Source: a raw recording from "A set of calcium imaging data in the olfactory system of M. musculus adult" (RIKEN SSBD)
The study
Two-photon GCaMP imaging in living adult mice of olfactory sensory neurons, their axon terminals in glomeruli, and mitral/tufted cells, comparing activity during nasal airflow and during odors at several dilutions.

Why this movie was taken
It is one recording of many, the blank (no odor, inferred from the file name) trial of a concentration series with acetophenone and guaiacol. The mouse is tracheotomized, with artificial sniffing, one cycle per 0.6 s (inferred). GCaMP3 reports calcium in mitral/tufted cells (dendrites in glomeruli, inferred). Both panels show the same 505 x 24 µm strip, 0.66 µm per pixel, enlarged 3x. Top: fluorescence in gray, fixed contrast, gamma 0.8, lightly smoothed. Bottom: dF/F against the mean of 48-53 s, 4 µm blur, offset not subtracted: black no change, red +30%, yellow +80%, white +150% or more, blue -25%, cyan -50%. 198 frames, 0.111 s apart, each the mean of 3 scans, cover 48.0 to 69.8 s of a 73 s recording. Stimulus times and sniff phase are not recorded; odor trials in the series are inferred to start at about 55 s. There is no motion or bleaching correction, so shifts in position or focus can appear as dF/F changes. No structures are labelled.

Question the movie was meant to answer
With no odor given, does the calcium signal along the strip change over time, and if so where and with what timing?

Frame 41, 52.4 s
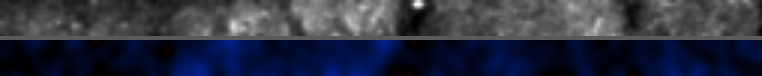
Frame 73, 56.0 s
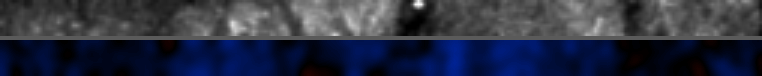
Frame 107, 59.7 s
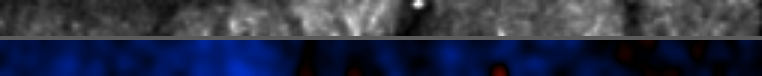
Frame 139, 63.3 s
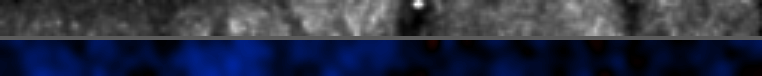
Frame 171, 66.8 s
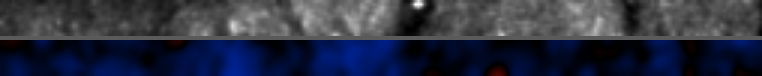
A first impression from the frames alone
A six-second, glomerulus-specific depression in a presumed blank trial, in the window where odor trials respond. The frames show several presumed glomeruli sinking from about 55.2 s and recovering near 61.7 s, while the tuft beside the gap stays level or rises slightly. The kymograph through the bright tuft shows peaks fading and troughs deepening, then recovery. Recovery excludes bleaching, and the spared neighbour argues against a uniform focus change. The timing matches the inferred odor window. Inference: a valve-linked flow change, solvent or residual odor weakens the tonic receptor drive of some glomeruli, or an inhibitory pathway engages. Extra light absorption by dilating overlying vessels could also dim some regions and not others. If blanks reliably do this, odor-evoked 'suppression' in the series would partly be a non-odor effect.

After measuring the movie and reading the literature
Brief dimming in a no-odor olfactory trial
In the one trial labelled blank that could be examined, two regions of a mouse's olfactory bulb dimmed by about 8-13% at the moment odor starts in the sister trials; the cause is untested, and leftover trace odor is only the likeliest of several candidates.

The cause of this event cannot be tested with the data at hand: there is one blank trial from one animal, and no record of valve, flow or odor. What follows separates what is seen from what is guessed.

Seen. Mitral/tufted glomeruli pulse with the 0.6 s artificial sniff. From about 55.3 s the bright tuft (B) falls by 12% and the area between the gaps (D, D2) by 13% and 8%; the left end (A) falls by 11%, the tuft beside the first gap (C) rises by about 5%, and the right end (E) stays level. Steps in B and D exceed every pre-stimulus step in five movies, though that comparison covers only 14.5 s; A and C stay inside it. So 2 of 5 regions carry the secure dip. Its onset lies within the 55.0-56.2 s range of B and C in four odor trials. B begins to recover near their offset at 61.5-61.8 s; D recovers gradually instead. Motion is below 0.2 pixel, and averaging three scans against the sniff rhythm cannot create the dip. Absorption by vessels fits poorly with the glomerular borders but lacks a red-channel control.

The first reader's description holds, with two limits: the spared tuft may be slightly excited, and the left end is less secure. The reader's list of causes cannot be decided.

Inferred. Trace acetophenone is my leading candidate, at about 40%. In B (down), C (up) and E (flat) the blank has the signs of acetophenone 1:300 and 1:900 and not of guaiacol, which excites all three in 2 of 2 trials. The blank also follows acetophenone by file number. But 2 of 5 regions speak against it: D is excited by acetophenone, and A tends upwards. The match over the left half of the strip (r 0.88 and 0.63) rests on the B/C contrast; over the whole strip it is weak, and within regions it is absent or negative. Carry-over would need D to be suppressed by a trace and excited by more. Such glomeruli have been reported (PMC11908152), and D's excitation does shrink with dilution, but lower dilutions could not be opened.

A solvent or clean-air change (25%) and chance (15%) remain live. A uniform drop in nasal flow is disfavoured, since B, C and E keep their sniff-locked amplitude; D and D2 lose half of theirs, so a local flow effect is not excluded.

Suppression of mitral/tufted glomeruli by odor is known. What is left is small: this particular blank may not be a clean zero baseline. Averaging all blanks, sorted by the odor given before, would separate carry-over, valve effect and chance.

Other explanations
1. Solvent, vial or clean-air change in the blank line (own odor, or removal of background odor): about 25%. Fits timing, D and A without a non-monotonic curve; does not predict the acetophenone-like B/C pair. Untested.
2. Spontaneous slow fluctuation falling in the window: about 15%. For: n = 1, null only 14.5 s, A, D and E wander, B sinks again at 67 s. Against: B, D and D2 steps exceed the null together, within 0.3 s of each other and at the odor onset time.
3. Valve-linked flow change or mechanosensory effect: about 13%. Against: B, C and E keep sniff-locked amplitude, so a uniform flow drop is disfavoured. For: D, D2 and A lose about 30-50%, so a glomerulus-specific effect stays open.
4. Vessel dilation, absorption or focus: about 7%. Against: no shift or texture change; change follows the B/C border, -12 to +3% over about 42 µm; within D the dip mirrors odor excitation (r -0.79 to -0.93 for x 425-620; weaker, -0.41 to -0.87, when D and D2 are taken separately). No calcium-independent channel, so not excluded.
5. Bleaching: excluded by recovery. Sampling beat between frames and sniffs: excluded by simulation.

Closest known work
Nearest opened: PMC11908152 (passages): awake mouse mitral/tufted glomeruli; suppression grows with excitation, and some glomeruli turn from suppressed to excited with concentration. Same: readout, mixed signs, the response class D would need. Differs: known odors, not a blank. Left as new: only that a single nominal blank shows such a pattern.
- PMC8578712 (passages): tuft GCaMP6f decreases to odor, read as reduced spiking; clean air between trials against extraneous odorants. Differs: odor given.
- PMC9352350 (passages): receptor-axon responses at picomolar-nanomolar concentration, blank and solvent controls, cleaning against inter-trial contamination. Differs: sensory input.
- PMC7335155 (passages): antagonism in sensory neurons; blank trials as noise threshold. Differs: receptor neurons, mixtures.
- PMC3027679 (abstract only): nasal flow reshapes bulbar odor response in rat; bears on the flow rival.

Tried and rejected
- Bleaching: rejected by recovery.
- Rigid motion: no shift above 0.18 px (a check failed on a software argument).
- Frame averaging and sampling beat: simulated, at most 0.01% steps and 0.3% window difference.
- Display scaling: dF/F panel agrees with the gray panel. Baseline gray differs about 1.8-fold between blank and odor movies, so percentages are not compared in absolute terms; signs are.
- Uniform loss of sniff drive: disfavoured, B, C and E keep amplitude.
- Guaiacol-like trace: B and D opposite in 2 of 2, E responds in 2 of 2.
- Whole-strip acetophenone match: weak, not used as support. Circular shifts are a poor null with five regions.
- My first version said the null covered about 25 s (it is 14.5 s) and left out A's mismatch with acetophenone; both corrected.

